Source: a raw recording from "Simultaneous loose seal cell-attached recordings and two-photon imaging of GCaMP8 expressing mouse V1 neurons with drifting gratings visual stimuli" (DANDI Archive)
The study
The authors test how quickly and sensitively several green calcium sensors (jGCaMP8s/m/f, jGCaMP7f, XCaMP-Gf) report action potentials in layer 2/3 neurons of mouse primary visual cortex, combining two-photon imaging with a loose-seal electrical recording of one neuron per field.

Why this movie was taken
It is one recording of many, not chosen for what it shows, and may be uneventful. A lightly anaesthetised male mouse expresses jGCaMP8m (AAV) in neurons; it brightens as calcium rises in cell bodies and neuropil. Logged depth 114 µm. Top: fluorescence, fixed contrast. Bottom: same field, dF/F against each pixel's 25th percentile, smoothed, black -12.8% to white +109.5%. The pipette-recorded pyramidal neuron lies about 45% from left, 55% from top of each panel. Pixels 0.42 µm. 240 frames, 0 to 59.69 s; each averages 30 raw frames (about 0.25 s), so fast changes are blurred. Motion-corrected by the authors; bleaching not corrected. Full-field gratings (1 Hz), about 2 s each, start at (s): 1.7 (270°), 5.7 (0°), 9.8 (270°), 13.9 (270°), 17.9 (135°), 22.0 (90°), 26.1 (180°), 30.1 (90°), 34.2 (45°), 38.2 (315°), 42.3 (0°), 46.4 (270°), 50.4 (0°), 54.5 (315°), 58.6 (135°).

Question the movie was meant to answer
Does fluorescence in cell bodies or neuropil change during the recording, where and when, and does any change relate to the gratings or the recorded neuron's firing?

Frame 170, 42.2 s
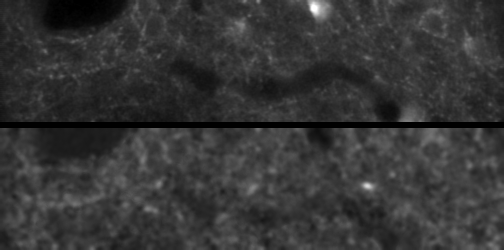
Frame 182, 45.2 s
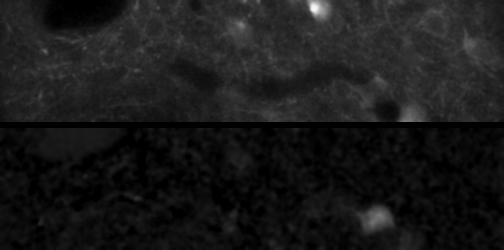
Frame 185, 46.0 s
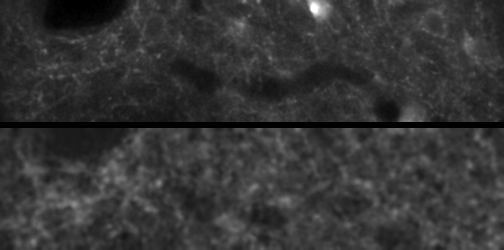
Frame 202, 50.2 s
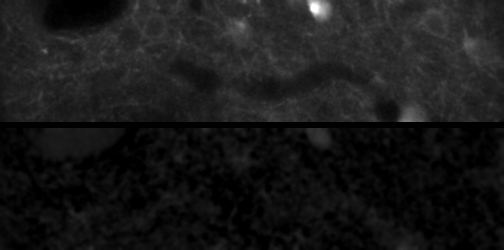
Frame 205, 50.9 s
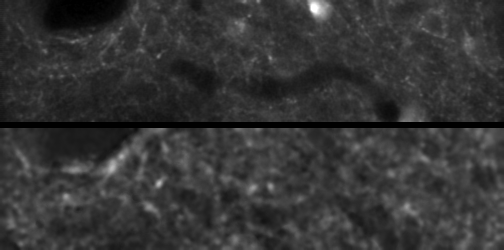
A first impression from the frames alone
The same isolated hotspot flashes twice, 15.7 s apart, with no soma or connected process lit. Seen: the spot lit at 42.2 s, nearly gone one sample later, reappears at 57.9 s at the same place with similar size and orientation. It is among the strongest small signals in the map, and neither flash is within a grating (42.2 s just precedes one; 57.9 s is in a gap). The notes treated it as a single event. Inference: a repeatable local source such as a dendritic segment with a local calcium event, a large bouton, or a process crossing the plane obliquely whose cell lies elsewhere. A fainter spot a few micrometres away at 8.5 s may be related. Repetition at one place argues against a noise hit or drifting debris.

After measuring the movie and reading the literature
A tiny brain spot flashes only between stimuli
In one mouse recording, a speck about 3.5 by 1.5 micrometres in visual cortex flashed 11 times in a minute at the same place, and all 11 clear flashes began while the screen was blank grey rather than showing moving stripes, which could mean that it belongs to a nerve cell quietened by the stripes, though one minute of data cannot prove this.

First, what could not be tested: the clip is one of several minutes at quarter-second averages, with no z-stack, cell label or native-rate data. The gap preference below was found after looking and rests on one site.

The spot is real. In frames 170 and 233 the brightest point of the whole change map is the same pixel, at 14.2 and 13.4 robust SD, and plain in the fluorescence panel. Residual motion never exceeds 0.1 pixel.

'Twice' is wrong. There are 11 flashes, all fitted to within about 1.7 pixels with the same tilt. All 11 onsets fall in grey blanks, in ten cycles covering seven grating directions. Shuffling intervals gives p = 0.00045 and a cycle-wise test 0.00055, but a circular shift gives only 0.017, and a looser threshold gives 13 of 14. Typical flashes injected into grating frames were all recovered; the weakest were recovered in 78%, against 90% in gaps.

The survey tempers this. Of 58 active sites in six movies, 5 were gap-only and 5 grating-only, both more than independent events predict, so activity clusters and simple p values are optimistic. Among compact sites, 4 of 57 preferred gaps and 7 of 57 gratings; gap-preferring spots occurred in the main movie and in 2 of 5 others, not in the second movie of this mouse.

No tested soma follows the spot, and coincidence with the recorded cell is at chance. Two distant small sites correlate slightly above the null. The neighbouring 8.5 s spot is separate. A faint shoulder extends 5-8 µm; a curved process meets the spot in one flash.

I infer an axonal varicosity, or a short axon segment crossing the plane, perhaps of a cell suppressed by gratings. Dendrite, spine and chance timing remain open. Latency of 0.3-2.0 s argues against a clean offset response; flashes coincide somewhat with higher local neuropil (p = 0.027).

Processing: averaging 30 raw frames and smoothing blurs duration and size and makes the 42.2 s flash straddle a grating onset; the percentile baseline sets amplitude. None can create a stationary recurring spot. Excerpting one minute could create the 11 of 11 timing by chance.

The source passages read do not report it. PMC7591255 already shows that gratings suppress many VIP cells in V1 and calls such cells long known. What remains new is one subcellular example.

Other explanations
(1) Dendrite crossing obliquely, back-propagated or local event. For: elongated profile, weak tail, process touching at 32.5 s. Against: that process lights in 1 of 11 flashes. About 20%.
(2) Single spine with synaptic calcium. For: compact. Against: 3.5 µm is long for a spine even with blur; no shaft seen. About 12%.
(1) and (2) compete with axonal identity; the next two compete with suppression.
(3) Spontaneous firing with gap timing by chance. For: post hoc, scattered latency, clustered events, equal numbers of gap-only and grating-only sites in the survey. Against: 11 of 11; familywise binomial p 0.0007 (9 sites) to 0.002 (58 sites), which assumes independent events and is too optimistic. About 30%.
(4) Network up-states. For: the ring was higher at onsets than at other gap times (12.1 against 6.5%, p = 0.027). Against: whole-field signal p = 0.066; three flashes came at low neuropil levels; does not explain silence in gratings. About 10% as sole cause.
(5) Motion, focus, noise, debris, display. Against: stability, raw panel, repetition. Under 2%.
(6) Process of the recorded neuron. Against: six flashes lack a spike within 0.6 s. For: lag-0 r 0.21, just inside the null maximum of 0.22 though above its 95th percentile of 0.16. Under 3%.

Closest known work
PMC7591255 (opened), nearest: in mouse V1, high-contrast gratings of all directions suppress a substantial fraction of VIP neurons, rarely other Cre lines; it describes suppressed-by-contrast neurons as a long-known 1-5% class and cites de Vries et al. 2020 (not opened). Same: active at blank, silent to gratings. Differs: identified somata, statistics over many trials; here one unidentified neurite spot under light anaesthesia.
PMC6664352 (opened): review; brief bouton transients report presynaptic firing; spines and dendrites also show local events. Same: compact fast signals. Differs: no stimulus suppression of an isolated spot in the passages read.
PMC13476559 (opened): dLGN boutons in V1 layer 2/3 imaged with axon-GCaMP8s during gratings. Same: single boutons in that layer. Differs: maps responsive boutons; suppressed ones not found in the passages read.
PMC8572142, PMC8918919 (not opened; abstracts): thalamic axon imaging in V1.
PMC10060165 (opened): source paper.
Left as new: only the single subcellular example, in this dataset.

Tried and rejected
Noise, drift, duplicate frames and dF/F scaling. Ring-subtraction artefact: regressed and raw-panel ring-corrected traces keep 11 of 11 and 12 of 12 in gaps at 4 SD. Reduced detectability in gratings: partial for the weakest flashes only. Recorded-cell link. Link to the 8.5 s neighbour and to the 32.5 s process. Offset-locked response: latency 0.3-2.0 s. A special excess of gap-only sites across movies: not supported, as grating-only sites are as common or commoner. The first compact-site script failed part way; the last three movies were rerun. Native kinetics not testable.

